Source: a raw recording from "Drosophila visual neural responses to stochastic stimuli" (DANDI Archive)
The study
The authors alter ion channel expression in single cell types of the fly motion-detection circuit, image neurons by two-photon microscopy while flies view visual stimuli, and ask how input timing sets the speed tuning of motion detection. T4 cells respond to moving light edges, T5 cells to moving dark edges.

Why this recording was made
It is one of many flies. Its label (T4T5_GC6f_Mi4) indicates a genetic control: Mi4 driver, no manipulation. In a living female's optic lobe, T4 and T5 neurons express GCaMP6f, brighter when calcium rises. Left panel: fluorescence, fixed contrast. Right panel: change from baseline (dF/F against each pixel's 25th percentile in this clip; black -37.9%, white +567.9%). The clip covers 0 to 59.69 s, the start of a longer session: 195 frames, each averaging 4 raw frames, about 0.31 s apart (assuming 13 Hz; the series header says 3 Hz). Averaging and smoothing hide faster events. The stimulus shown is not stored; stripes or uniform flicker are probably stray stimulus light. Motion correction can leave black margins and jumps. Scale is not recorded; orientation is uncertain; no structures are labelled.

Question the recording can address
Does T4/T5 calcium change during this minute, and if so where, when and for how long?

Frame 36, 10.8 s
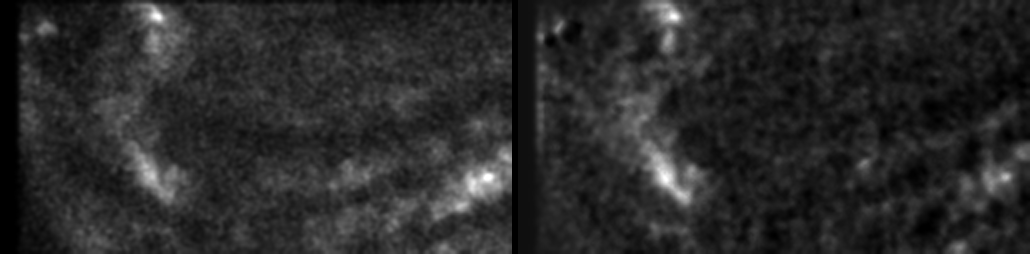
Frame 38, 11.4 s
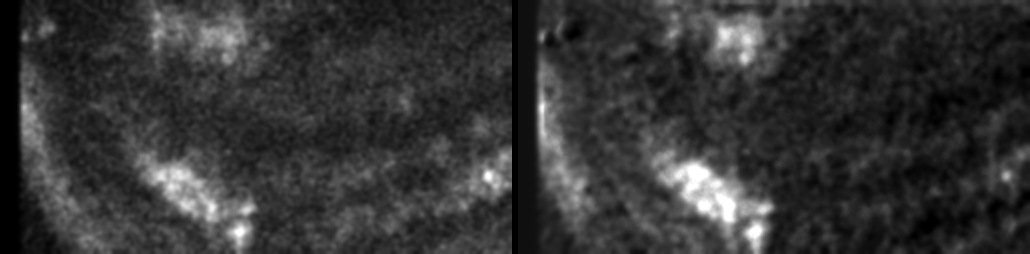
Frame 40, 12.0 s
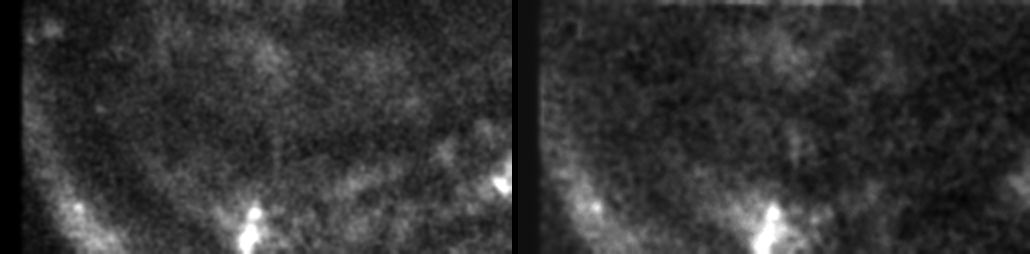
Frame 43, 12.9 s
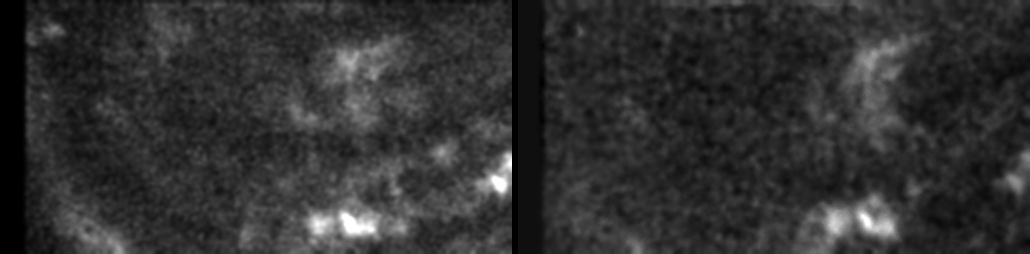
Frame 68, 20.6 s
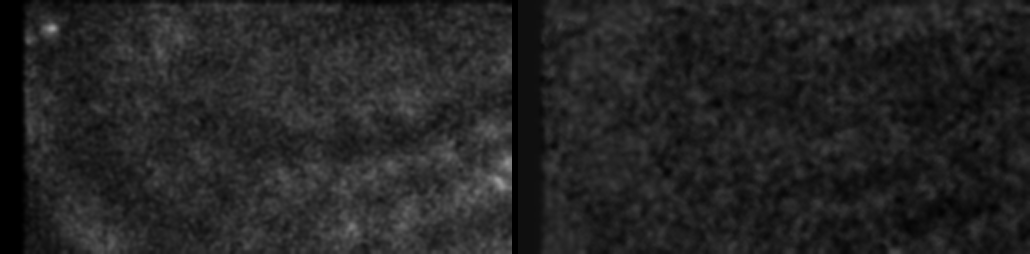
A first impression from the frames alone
Upper activity moves outward in two bouts whose lower waves run in opposite directions. Frames: in bout 1 the upper group steps outward (10.8, 11.4, 12.0, 12.9 s) alongside an outward lower wave. In bout 3 the lower wave runs inward (33.5 to 35.4 s), yet the uppermost activity again moves outward and contracts to the field edge (33.8, 34.2, 34.8, 35.4 s), while a middle group moves inward. A fixed mirror-reversed map of one edge would reverse the upper order too, so the notes' reversed-map idea does not explain both bouts. Inference: two edges, edges of different orientation, overlapping layers with different tuning, or different stretches of tissue taken for one path.

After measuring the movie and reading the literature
Upper activity mostly reverses; one edge strip differs
In this one fly, the left part of the upper tissue lit up in opposite orders in the first and third bouts, as expected if visual edges swept one way and then back; one thin strip at the upper right departs from this, and it switches on and stays on more than it carries a moving wave.

What could not be tested comes first. There is no stimulus log, no second bout 3, no layer label, and four raw frames are averaged into each 0.31 s frame. The cause of anything below is therefore inferred.

T4 and T5 neurons form an ordered map of visual space, so an edge moving back should light tissue in reverse. The first reader said the upper tissue broke this rule, moving outward in both bout 1 and bout 3 although the lower wave had turned round.

That is wrong for the left part of the upper tissue. Between x65 and x165, peaks run outward in bout 1 (36.4 to 41.5) and inward in bout 3 (117.6 to 110.7 read outward), and shared blocks reverse (27 blocks, rho -0.66). The result needs windows that isolate the main wave; with wide windows it disappears (rho -0.13). The lower left (57 blocks, -0.68) and left arc (30 blocks, -0.87) reverse under both. Adding bout 1 and bout 3 latencies gives nearly one value: 67% of 291 blocks lie within 1.5 frames of 154.5, against 24% shuffled. All five other flies show a similar sum, and four of five reverse their order. Opposite sweeps of a shared stimulus explain this best.

The first reader is partly right further out. In the upper middle (x165-205), 24 of 26 blocks have mirrored timing, yet their internal order is the same in both bouts (rho +0.49), within a span of about two frames. In the upper right only 5 blocks can be compared, and 1 fits the mirror. There a strip turns on at frame 114, after the middle patch at 112, while bands below move inward.

The strip looks less like a passing front than a separate response. Its outer 45 px peak within one frame (trend p = 0.16), it stays above half-maximum for 8 frames against a median of 3 in 94 same-size boxes, it peaks again at frame 121, and it is silent at the mirrored time in bout 1. A blob just below it obeys the mirror. Still, a fast outward front remains possible: averaging four raw frames could make one look simultaneous, and the pixels overlap with bout 1 more than chance. Registration and top-margin effects in frames 113-115 do not explain frames 118-122; axial motion could contribute. The clip ends before bout 5 could retest it.

An ordered T4/T5 map is in print (PMC8769539). What remains is one unexplained strip, in one event of one fly. The source paper could not be opened.

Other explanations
Identity of the strip and rivals to (2); they overlap, so they need not sum to 1.
- Layer or neuropil with different tuning: 35%. For: responds strongly only in bout 3 of the 4 complete bouts, along the tissue's upper border. Against: unlabelled, one event.
- A second edge or other stimulus feature in bout 3: 15%. For: late event at f121-123 at x170-190 and in the strip. Against: 5 of 5 other flies share the single mirrored sum; lower bands do not run outward.
- A true outward front through the patch and strip: 20%. For: 111 to 115 in order, rho +0.49 in the patch and bout 2 v 3 order +0.71. Against: no significant gradient in the outer 45 px.
- One edge crossing a curved section twice: 10%. Against: strip silent at about f40 in bout 1.
- Motion or frame-edge artefact: 5-10%. Frames 113-115 shift about 2 px with a dark top margin; frames 118-122 shift under 1 px and the strip is still bright. Axial motion is untested.

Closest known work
Nearest: PMC8769539 (opened, passages). T4/T5 terminals imaged in the lobula plate during moving light and dark edges at 20 deg/s; states T4/T5 are retinotopically organised and maps tuning by layer. Same: cells, GCaMP6f, ordered map. Differs: tuning, with no front latencies in the passages read. Left over here: only the strip's prolonged response in one bout.
- PMC6797552 (opened, passages): the horizontal axis inverts between medulla and lobula; lobula and lobula plate connect without crossing. Anatomy only.
- PMC5047565 (opened, passages): regions of T4/T5 terminals that respond to one direction only; a precedent for a selective patch, without the time course.
- PMC10522332 (opened, passages): three-screen T4/T5 imaging at 6-13 Hz; does not identify this clip's stimulus.

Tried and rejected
- dF/F latency maps in wide windows: mix early, main and late events. Replaced by tight windows, chosen after seeing the bouts; the dependence on window is reported.
- Positive rho with x in the top right (+0.60) as proof of outward travel: not sufficient, since the outer 45 px peak within 1 frame.
- Separate pixels as the full answer: rejected, 191 corner pixels pass in both bouts.
- Bout 5 as a repeat of bout 1: lag 158 frames, correlation 0.68 over 11 frames, but the clip ends too early to test the strip.
- Bout 4 as a strip test: silent beyond about x200.
- Dark-edge bouts 2 and 4: opposite order (152 blocks, rho -0.58), but the sum is looser (quartiles 234.4-238.6).

